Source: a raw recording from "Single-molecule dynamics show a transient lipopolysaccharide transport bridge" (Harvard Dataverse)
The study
The authors image single molecules of the machine that carries lipopolysaccharide (LPS) from the inner to the outer membrane, in bacteria inferred to be live Escherichia coli. One subunit (LptA, B, C, D or E) is dye-labelled in each recording.

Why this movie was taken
It is one of several LptB recordings in cells carrying arabinose-inducible extra wild-type LptC. This is an uninduced control (no arabinose); others are induced. Yellow to white: labelled LptB, the cytoplasmic ATPase of the inner-membrane complex (tag and dye unknown), by TIRF, which lights only the cell side next to the coverslip. Blue: cell bodies from one inverted phase-contrast still taken about 27 s earlier and repeated in every frame, so it cannot show change and may be offset. No stimulus. 150 frames, 0.10 s apart, 0 to 15.2 s, the start of a 51 s recording. Spot-rich 30.7 µm crop, 0.080 µm per pixel; lightly smoothed, static background subtracted, fixed contrast, brightest objects saturated, no bleach or drift correction. Spots can vanish by bleaching, blinking or leaving the lit zone; some may be dye on the glass. Brightness and spot counts cannot be compared between movies.

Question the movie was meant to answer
How do single LptB molecules move without induction of extra LptC, for comparison with induced cells?

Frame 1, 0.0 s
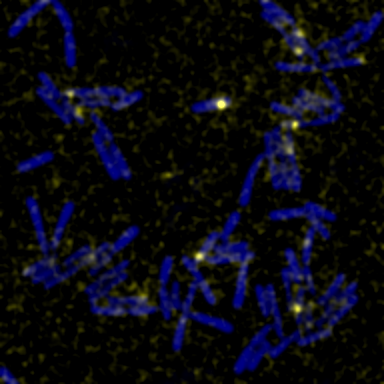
These rod-shaped cells, probably E. coli, carry LPS from the inner membrane, where it is made, to the cell surface. Other work shows that two LptB subunits sit on the cytoplasmic face of LptF and LptG and use ATP to drive LPS extraction from the membrane. LptC, anchored beside LptFG, passes the LPS to LptA, which forms a periplasmic bridge to LptD and LptE in the outer membrane. An inner-membrane complex free of a bridge should diffuse along the membrane, whereas one joined through LptA to the outer membrane should be nearly immobile, so LptB's motion can report on bridging. Here the extra LptC is not induced, so its supply should be near the cell's own level, apart from any promoter leak.

At the start, labelled LptB is sparse: a few compact spots lie on or at the edges of cells, the brightest near one end of an isolated rod, while most cells show none. That spot may hold several labelled molecules, since LptB works as a dimer. Fainter haze over some cells could be LptB moving during the exposure or lying deeper in the lit zone. A weak spot in open ground is probably dye on the glass. One frame cannot separate tethered from mobile LptB; persistence in place will.

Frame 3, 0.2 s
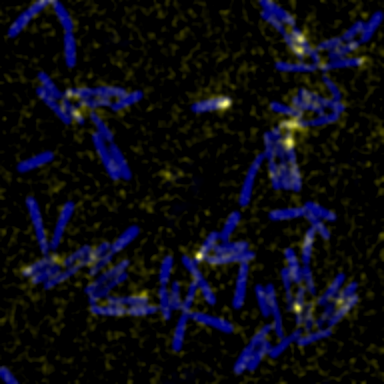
LptB appears to show two behaviours, one holding place and one shifting within a tenth of a second. The clearest mover is in the packed cells below the upper cluster: a faint LptB smear sharpens by 0.1 s, and its peak steps about 0.3 µm toward the upper cluster in each frame, roughly 0.6 µm in all by 0.2 s. That is what an inner-membrane complex diffusing without a bridge should do. In the isolated rod, the compact spot spreads into a patch along the end of the cell by 0.1 s and is brightest nearer the pole at 0.2 s, a shift of about 0.3 µm. That step is also plausible for unbridged LptB, but if several labelled LptBs share this cell end, blinking or bleaching of one could also shift the peak.

By contrast, the spots at the corner of the lower central cluster and in the group of rods beside it stay put through all three frames, as LptB held by a bridge would. Three frames are too few to call them tethered, and stuck dye would look similar. The off-cell spot brightens and fades in place, so brightness alone does not report LptB's state.

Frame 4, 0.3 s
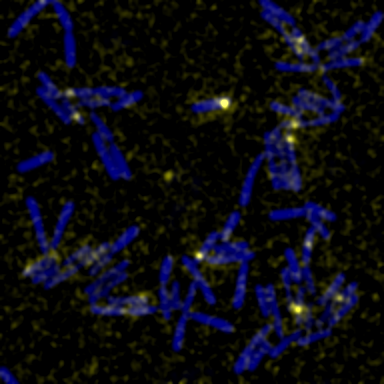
LptB at the end of the isolated rod now holds its position near the pole and forms a compact, brighter spot. This fits a complex that has slowed or been caught by a bridge, but the polar cap also confines movement, and one still interval cannot distinguish these.

LptB in the packed cells steps on toward the upper cluster by about another 0.25 µm, its third step in the same direction, so it now lies about 0.9 µm from where it started. Steps of this size suit an unbridged complex: another E. coli inner-membrane protein, TatA, diffuses at about 0.13 µm²/s (PMC4276291), which gives a typical step of 0.2 to 0.3 µm in 0.1 s. Just above it, an elongated LptB signal about 2 µm long shrinks to a compact spot. A single LptB probably did not sweep that length in one frame; more likely several labelled molecules overlapped and some faded or left the lit zone.

The spots at the corner of the central cluster and in the nearby rods stay in place, modestly strengthening the case for immobile LptB, although stuck dye remains possible.

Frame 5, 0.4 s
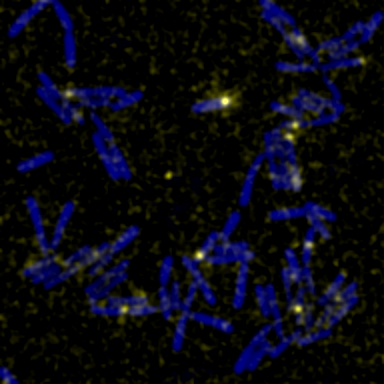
LptB near the pole of the isolated rod holds its place for a second interval, its peak moving no more than about 0.1 µm, while a faint signal appears further along the same cell. This is what a bridged complex beside freely diffusing LptB would look like, though polar confinement still fits.

Between the upper cluster and the packed cells, the two LptB spots part in behaviour. One stays within 0.1 µm. The other takes another step of about 0.25 µm toward it, so this LptB has now covered about 1.1 µm in 0.4 s in the same direction, as an unbridged complex can over a few steps. At the far end of the packed cells, LptB brightens as a smear roughly 1 µm long. That is probably unbridged LptB blurred by movement during the exposure, or several molecules together.

In a rod of the lower cluster, hazy LptB gives way to a compact spot, which could be slowing or one dye brightening. The spots at the corner of the central cluster and in the nearby rods remain fixed, so immobile LptB persists here.

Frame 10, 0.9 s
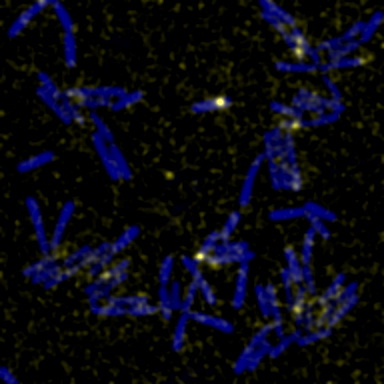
LptB near the pole of the isolated rod now looks mobile but slow. It holds still until 0.6 s, then its peak moves inward along the cell by about 0.4 µm over the next 0.3 s. The fixed spot at the corner of the central cluster shifts by less than 0.1 µm, so stage drift is not the cause. The earlier suggestion of a bridge here weakens: the complex probably paused and crept on, or changes in emission among several labelled LptBs moved the peak.

Of the two LptB spots between the upper cluster and the packed cells, one stays in place while its neighbour drops out between 0.7 and 0.8 s. Such an abrupt loss without a track leading away suggests bleaching or blinking, though fast escape is possible, and it says nothing about a bridge breaking.

The immobile LptB at the central corner has now persisted for 0.9 s, as expected of a bridged complex, or of stuck dye.

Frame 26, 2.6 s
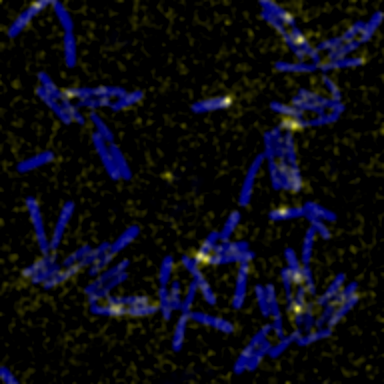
LptB at the end of the isolated rod moves slowly back to the pole. The bright spot holds its inward place until 1.8 s, then its single peak shifts about 0.3 µm poleward by 2.0 s and about 0.7 µm by 2.6 s, dimming at 2.1 to 2.2 s and brightening again at 2.3 s. No second peak stands beside it, so one unbridged complex creeping along the cell, blurred or partly out of the lit zone on the way, fits well; alternating dyes remain possible.

In a long rod of the topmost cluster, a newly visible LptB shifts about 0.4 µm between 1.7 and 1.9 s and then stays within about 0.2 µm to 2.6 s, as a mobile complex caught by a bridge would.

Immobile LptB persists at the central corner, while a companion draws closer from about 1.2 µm away near 1.2 s to about 0.6 µm by 2.6 s. This is what unbridged LptB beside a bridged complex would look like. Among the crowded lower rods, the fixed LptB dims by about a quarter at 2.2 s and recovers in the same place, so brightness can vary while the complex stays anchored. LptB newly visible by 2.6 s in the rod below the packed cells may have entered the lit zone or recovered from a dark state.

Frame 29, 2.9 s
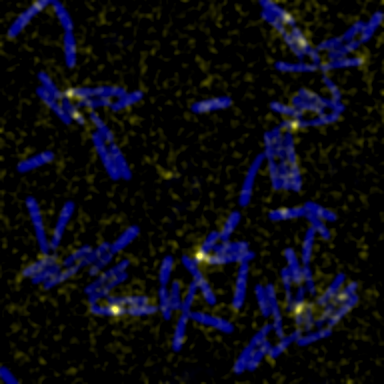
LptB now sorts more clearly into spots that hold place and signals that come and go beside them. At the central corner the companion signal has faded or moved off, leaving one compact spot that has not shifted, and in the rods below the V-shaped pair an LptB that lit up at about 2.6 s is bright and still. LptB that stopped in the topmost cluster also keeps its place. This fits bridged complexes beside freer ones, though dye on the glass could also stay fixed.

LptB at the pole of the isolated rod is present at 2.7 s and gone by 2.8 s, leaving only haze along the cell. One dye switching off is the simplest cause, but LptB could have slipped around the pole out of the lit zone, so the loss does not show a bridge breaking.

Between the upper cluster and the packed cells, one LptB stays while a weak signal beside it fades within about 0.3 s. That signal lies nearly 1 µm from where the neighbour vanished at 0.8 s, so it is probably another molecule passing or flickering rather than the same dye recovering.

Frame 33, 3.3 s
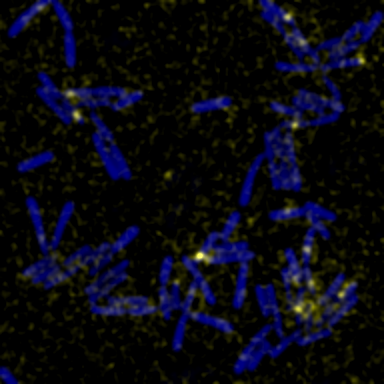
Stationary and changeable LptB still coexist, and a short-lived still signal is lost. In the rods below the V-shaped pair, the compact LptB that had lit up at about 2.6 s dims in place over 2.9 to 3.1 s and has become faint haze by 3.2 s, after little more than half a second. Several dyes switching off in turn could explain this, as could LptB leaving a brief hold and blurring by diffusion; no track leads away, so bridge breakage is not shown.

The spots at the central corner and among the crowded lower rods hold position, as tethered complexes would, with stuck dye still possible. Around the latter, LptB becomes more widespread: patches appear in neighbouring rods from 3.1 s, one peak shifts about half a micrometre in 0.1 s, and a broad signal over 1 µm wide lies beside the fixed spot at 3.3 s. That probably reflects several unbridged complexes moving or recovering from dark states. A lone spot at the far end of the central cluster lasts only one frame, too briefly to interpret.

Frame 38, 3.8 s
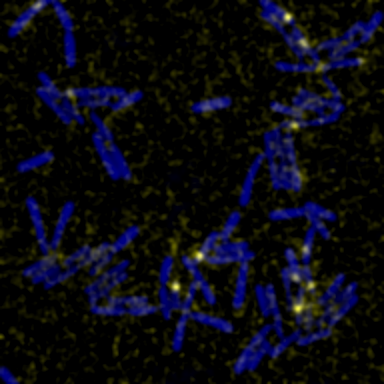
LptB becomes visible in the near-parallel pair of rods beside the central cluster. A faint signal from 3.1 s turns compact and bright at 3.4 s and stays within about 0.2 µm to 3.8 s. This is about 5 µm from the spot lost below the V-shaped pair, in a different cell, so it must be another molecule; it may have been caught by a bridge, recovered from a dark state, or stuck to the glass.

Among the crowded lower rods, the broad LptB signal resolves into a compact companion about 1 µm from the fixed spot at 3.5 s, then disperses by 3.6 s while the fixed one stays. That fits brief slowing of a mobile complex, or one dye flickering. In the upper-left cluster, one LptB vanishes between 3.4 and 3.5 s with no track away, most simply bleaching, while its neighbour holds. The central-corner LptB dims without moving, so it has probably lost some fluorescence while its anchorage is unchanged.

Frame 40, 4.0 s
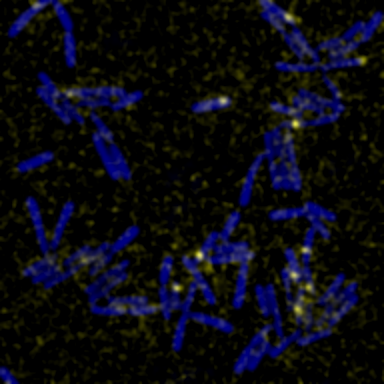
LptB is again visible near one end of the isolated rod, after that end had shown only haze at 3.8 s. A faint signal appears there at 3.9 s and condenses into a compact spot by 4.0 s. An LptB recovering from a dark state, one returning to the lit zone, or a mobile one slowing would each look like this, so the loss at 2.8 s need not have been permanent bleaching.

Among the crowded lower rods, one LptB spot stretches to about 1 µm at 3.9 s and is compact again by 4.0 s, within about 0.3 µm of its start. Brief movement of an unbridged complex would fit, but so would a neighbour flickering on. In the upper cluster, one LptB spot fades to haze over 0.2 s and another at a rod junction vanishes by 3.9 s, without clear tracks away.

The LptB spots at the central corner and in the near-parallel rods dim by 4.0 s but move no more than about 0.1 µm, still consistent with bridging or stuck dye.

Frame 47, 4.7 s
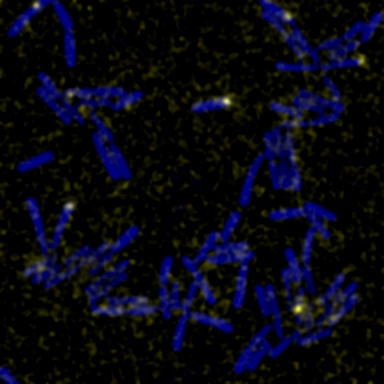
LptB at the central corner goes dark in one step, most simply because its dye switched off rather than because a bridge broke. It had kept its place with a scatter of only about 0.05 µm for 4.1 s, no more than a spot stuck off the cells shows, and is absent by 4.2 s with no track away and no return by 4.7 s. LptB in the near-parallel rods, visible for under a second, fades over the same two frames. Between the upper cluster and the packed cells, the long-lived LptB drops to about three quarters of its brightness from 4.3 s and is weaker still at 4.7 s without moving. Loss of one of several dyes would do this, which suits LptB's dimeric complex, though blinking fits too.

LptB among the crowded lower rods stays fixed while companions fade. In the isolated rod, LptB spreads into haze by 4.3 to 4.5 s, then condenses about 0.3 µm nearer the pole, as a mobile complex slowing at the cap would, or a second dye lighting up. LptB also gathers at the tip of one rod in the V-shaped pair, perhaps likewise held by the pole.

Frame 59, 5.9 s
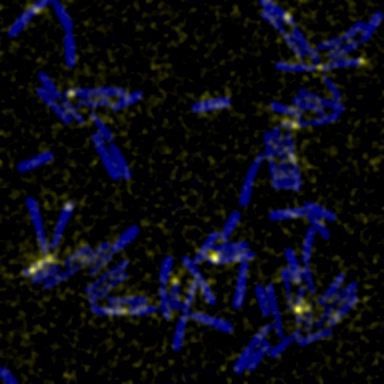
LptB lights up at a new place inside the central cluster, while the corner that went dark at 4.2 s stays dark. The new signal emerges at about 5.4 s, is bright by 5.7 s and lies more than 1 µm from the corner, so it is another LptB and not recovery of the anchored one. In the near-parallel rods, LptB is compact at 5.6 to 5.9 s about 0.4 µm from its earlier site, which could be the same complex after a dark gap or a second one stopping nearby.

At the base of the V-shaped pair, diffuse LptB becomes concentrated toward the outer end of a rod by 5.4 s, then forms a streak about 1.6 µm long with three peaks at 5.8 to 5.9 s. Three peaks at once report several molecules rather than one fast complex. LptB at the V-shaped pair's tip stays polar while its brightness fluctuates.

In the isolated rod, LptB fades to haze, returns to the pole at 5.3 to 5.5 s, then appears inward before dispersing, consistent with unbridged diffusion or alternating dyes. The fixed LptB among the crowded lower rods, the dimmed one above the packed cells and the one caught in the topmost cluster do not move, whereas a spot on the rod below the packed cells holds place from 4.8 to 5.4 s and then fades.

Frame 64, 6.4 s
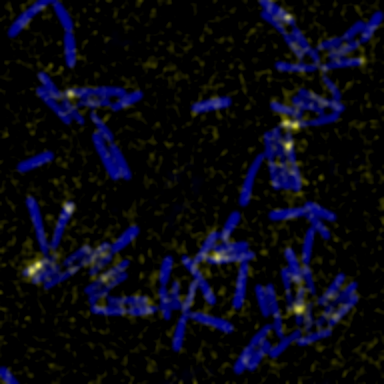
LptB in the packed cells moves as an unbridged complex would. It is compact at 6.0 to 6.1 s, blurs at 6.2 s, and is compact again by 6.4 s about 0.9 µm nearer the upper cluster, having passed a point in between at 6.3 s. Meanwhile the long-lived LptB just above it stays put, so mobile and held complexes lie within 2 µm of each other.

At the base of the V-shaped pair, the three-peaked streak shortens. The outer LptB stays within about 0.3 µm, while the two inner peaks merge by 6.1 s and the remaining one lies only 0.6 µm from the outer by 6.4 s. A mobile complex approaching a held one would do this, but the middle position was already lit at 5.9 s, so fading of the innermost molecule explains much of the change.

In the central cluster, the LptB that lit up at 5.7 s begins to creep, by about 0.3 µm. LptB in the rod below the packed cells condenses for about 0.2 s and disperses, too briefly to suggest a stable bridge. The fixed LptB among the crowded lower rods holds. In the near-parallel rods, the signal vanishes again by 6.0 s, so whatever stopped there shone for under half a second.

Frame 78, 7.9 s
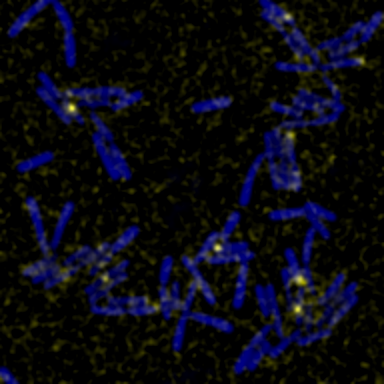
One long-lived immobile LptB is lost and a slow mover stands out. Between the upper cluster and the packed cells, the LptB that had kept its place with a scatter of about 0.07 µm since 0.0 s disappears after 6.7 s, most simply a dye failing on an anchored complex. Just below it, LptB in the packed cells continues toward the upper cluster by about 1 µm by 7.8 s, in short steps with dim intervals, as a slowly diffusing unbridged complex would.

Inside the central cluster, LptB creeps another 0.4 µm to 6.7 s, then lingers and brightens until 7.3 s and is gone by 7.5 s. A second LptB, distinct by 6.9 s and about 1 µm away, holds within about 0.2 µm to 7.9 s, as a bridged complex or stuck dye would. Both lie well inside the corner that darkened at 4.2 s.

The streak at the base of the V-shaped pair disperses to haze by 6.9 s, and the pair's tip has darkened by 6.6 s. Several dyes failing, or freed LptB blurring, could explain the streak's loss. Among the crowded lower rods, the anchored LptB still holds, while a companion over 2 µm away emerges from haze and brightens by 7.9 s. In the upper-left cluster, a second LptB appears about 1.2 µm from the long-lived spot, in the rod where one was lost at 3.5 s.

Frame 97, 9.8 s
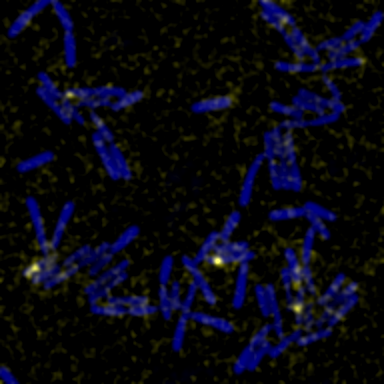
LptB that was held for seconds begins to move. In the topmost cluster, the complex that stopped at 1.9 s had kept its place with a scatter of about 0.06 µm for some 7 s; from 9.1 s it dims and wanders by up to about half a micrometre within its rod. Release from a bridge would look like this, although bleaching of a held LptB as a mobile one arrives could mimic it.

LptB inside the central cluster looks mobile or made up of several molecules. Its compact signal holds to 8.2 s, a brighter one lies about 0.8 to 0.9 µm away at 8.3 to 8.5 s, only haze remains at 8.6 to 9.0 s, then LptB shines at 9.5 s and shifts roughly 0.5 µm by 9.8 s.

LptB at the near end of the packed cells creeps on to 8.5 s, then a peak appears about 0.8 µm nearer the upper cluster by 8.6 s, perhaps escape from a pause, before fading by 9.1 s.

By contrast, LptB among the crowded lower rods stays within about 0.2 µm while its companion flickers and shifts, so it remains the best candidate for a bridged complex, or stuck dye. At the base of the V-shaped pair, LptB lights up at two sites together at 8.9 to 9.2 s, supporting several molecules there. In the upper-left cluster, one LptB is dark by 8.2 s while its dimmer neighbour holds.

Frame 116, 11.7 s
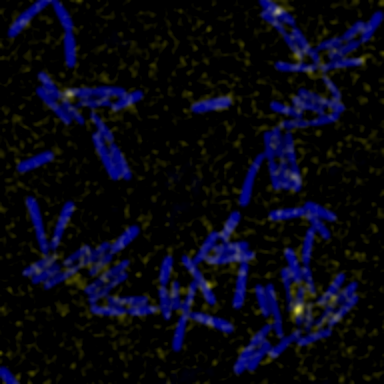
LptB gives three strong cases of immobility: one spot among the crowded lower rods, one in the upper-left cluster and one at a rod tip in the topmost cluster are lit throughout and scatter by only 0.05 to 0.07 µm. A polar cap several tenths of a micrometre wide would allow more movement than the tip shows. Complexes bridged to the outer membrane would be this still, as would stuck dye.

In contrast, the topmost cluster's formerly held LptB is displaced about 0.5 µm along its rod at 10.0 to 10.6 s, goes dark at 10.7 to 11.0 s, and a signal about 1 µm from the old site shines at 11.1 to 11.7 s. Movement after release fits, or a second molecule.

LptB inside the central cluster stays compact to 10.7 s while creeping by about 0.4 µm, dims at 10.8 to 10.9 s, flickers weakly at 11.2 to 11.4 s and is gone by 11.5 s. This supports a slow, unbridged complex or several molecules there.

Between the upper cluster and the packed cells, three LptB peaks 1 to 1.7 µm apart show together at 10.8 s, then fade by 11.4 s, direct evidence of several molecules. The companion among the lower rods goes dark and returns near the same place, favouring blinking over escape. At the base of the V-shaped pair, LptB is haze by 10.4 s, with no track away.

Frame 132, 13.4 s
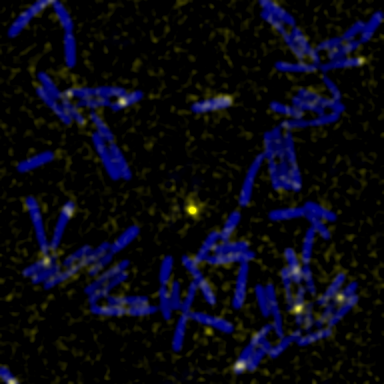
LptB immobility needs a stricter reading, because a very bright off-cell spot appears in open ground at about 12.6 s and stays fixed to 13.4 s. It is probably a dye or labelled debris on the glass, so stillness alone cannot prove a bridge to the outer membrane.

Among the crowded lower rods, the persistent LptB dims at 12.5 s beside a hazy neighbour, then brightens again in place, favouring a blinking anchored complex over escape. Just above it, LptB gathers by 12.2 s, holds within about 0.2 µm from 12.5 to 13.1 s and blurs by 13.4 s, as a complex held for about a second would, or one dye dimming. In the central cluster, by contrast, an intense spot at 12.5 s becomes dimmer signal along the adjoining rods and is haze by 13.4 s, perhaps several molecules spreading or bleaching.

In the upper-left cluster, the long-lived LptB still holds, and another has appeared about 4.5 µm away near the end of a rod. It is lit from 12.8 s, fades at 13.2 to 13.3 s and is back within about 0.3 µm by 13.4 s, so it blinks or makes short movements. LptB in the isolated rod brightens again toward its usual pole but spreads along the cell, as unbridged complexes would.

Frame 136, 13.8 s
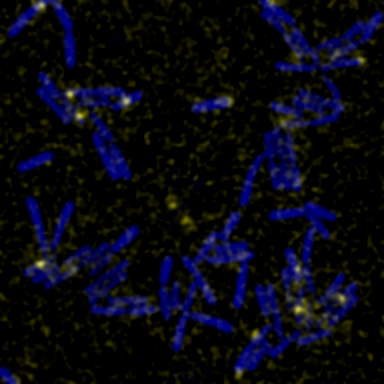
LptB just above the fixed site in the crowded lower rods is compact and bright again at 13.5 to 13.6 s where it had blurred, then dims by 13.8 s. That favours a held complex with a flickering dye over the brief hold and escape I allowed earlier; the fixed LptB below it still holds.

In the isolated rod, LptB spread along the cell at 13.4 s condenses at the pole by 13.5 to 13.6 s, then fades, as a mobile complex slowing at the cap or a second dye lighting up would. In the upper-left cluster, one LptB shifts about 0.3 µm, then stays, while another gathers at a rod end from 13.6 s.

The bright off-cell object dims, and by 13.7 s two fainter spots lie roughly 0.8 and 1.5 µm from its site. My reading of it as stuck on the glass looks too simple: it may be loosely held debris that came free. LptB at the V-shaped pair's tip is dark by 13.8 s.

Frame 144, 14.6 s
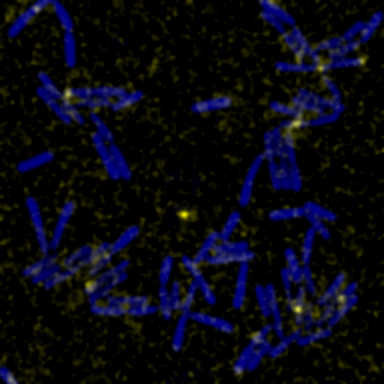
LptB at the fixed site in the crowded lower rods stays within about 0.2 µm, dimming at 13.9 and 14.2 s but always recovering in place, as a bridged complex with a flickering dye would, or stuck dye. A companion more than 3 µm away also holds, while the one just above is gone by 13.9 s, most simply a dye switching off.

In the upper-left cluster, three compact LptB signals become one. The spot nearest the lower rods dims, brightens briefly and is lost by 14.3 s; the rod-end spot fades in place by 14.6 s. Neither leaves a track, so bleaching or blinking explains this better than release.

LptB between the upper cluster and packed cells condenses from haze, holds within about 0.3 µm to 14.3 s, then blurs toward the packed cells, as a pausing mobile complex or overlapping molecules would.

Off the cells, one bright spot replaces the two faint ones by 13.9 s and stays fixed. Debris settling on the glass again could do this, renewing the warning that stillness need not mean bridging.

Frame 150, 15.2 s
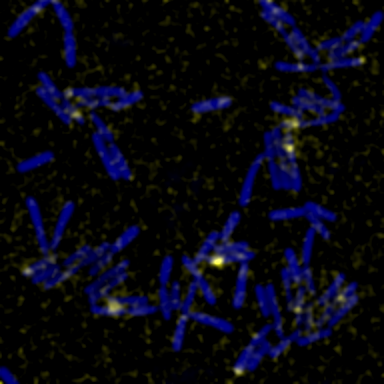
LptB ends the interval with the same mixture of fixed and changeable signals. In the rods below the V-shaped pair, one LptB signal disappears after 14.6 s as another emerges about 3 µm away, too far for likely diffusion of one complex in 0.1 s. The new one, close to where fainter LptB had shown at 14.1 to 14.3 s, flickers within about 0.3 µm until 15.1 s, then broadens and shifts roughly 0.6 µm, as a complex leaving a pause, or overlapping molecules, would.

LptB among the crowded lower rods still dims and brightens in place, remaining the best candidate for bridging. In the upper-left cluster, a second LptB returns by 14.7 s and holds within about 0.3 µm beside the long-lived one, and the rod-end signal lost at 14.6 s is briefly back near its old place, so both earlier losses may have been blinking.

LptB peaks about 2 µm apart shine together at the packed cells by 15.2 s, showing separate molecules. An intense central-cluster spot lights up only in the final frame, so how long it stays is unknown. The off-cell object fades without moving, so it can flicker while stuck: uninduced LptB appears mixed, but stillness alone does not measure bridging.

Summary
LPS leaves the inner membrane through LptB2FG and LptC, then crosses an LptA bridge to LptDE in the outer membrane. From other work, a bridged inner-membrane complex should be nearly immobile and an unbridged one should diffuse, so LptB's motion can hint at bridging. In these uninduced cells, LptB shows both behaviours. Three sites, among the crowded lower rods, in the upper-left cluster and at a rod tip of the topmost cluster, carry compact LptB from 0.0 to 15.2 s with a scatter of only 0.05 to 0.07 µm. Two more stayed as still until their signal was lost, at the central corner (to 4.1 s, not seen again) and between the upper cluster and the packed cells (to 6.7 s). Elsewhere LptB moves: in the packed cells it covers about 1.1 µm in 0.4 s, in the isolated rod it shifts 0.4 µm inward and later 0.7 µm back to the pole (0.6 to 2.6 s), and inside the central cluster it creeps about 0.8 µm (5.5 to 6.7 s). Most losses left no track. Some signals returned in place, favouring blinking; others did not, favouring bleaching; none shows a bridge breaking.

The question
The movie answers partly. Without induction, LptB appears mixed: some signals stay fixed for seconds, as bridged complexes would, and others shift or blur within tenths of a second, as unbridged ones would. The fixed ones scatter no more than an off-cell spot stuck on the glass (about 0.06 µm, 0.0 to 3.4 s), so their residual motion is at the measuring limit and stillness alone does not prove bridging. It is tighter than confinement alone need be: TonB, an unrelated inner-membrane protein, roams a region about 0.27 µm in radius (PMC5147803). The fraction in each state is not given, because molecules overlap, blink and leave the lit zone. In a rough comparison of two uninduced and two induced recordings, leaving out the always-lit sites, LptB was seen again within about 0.2 µm one second later for 20 to 33% of signals without and 9 to 20% with induction. That hints at more mobile LptB with extra LptC, but so few recordings cannot establish it.

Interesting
1. In the topmost cluster, LptB shifts 0.4 µm and stops at 1.9 s, holds for about 7 s with a scatter of 0.06 µm, then wanders from 9.1 s; a signal about 1 µm away shines by 11.7 s. This could be capture and release by one bridge, or bleaching of a held LptB followed by another molecule. Confidence is moderate for the sequence, low for release. Sparser labelling with LptD imaged in a second colour would test it.

2. LptB at one rod tip is lit throughout and moves less than a polar cap should allow, whereas LptB at the isolated rod's pole comes and goes over 0.4 to 0.7 µm. The tip may carry a lasting bridge, or dye on the glass. Confidence is low; compare with a freely diffusing inner-membrane protein and unlabelled-tag controls.

3. LptB recurs in one part of the central cluster, bright at 6.5 to 7.3, 9.5 to 10.7, 12.5 and 15.2 s, while creeping by several tenths of a micrometre. A slow complex with a blinking dye, or a place that several molecules visit, would fit. Confidence is low; fixed cells would measure blinking, and LptA depletion would show whether bridging slows it.

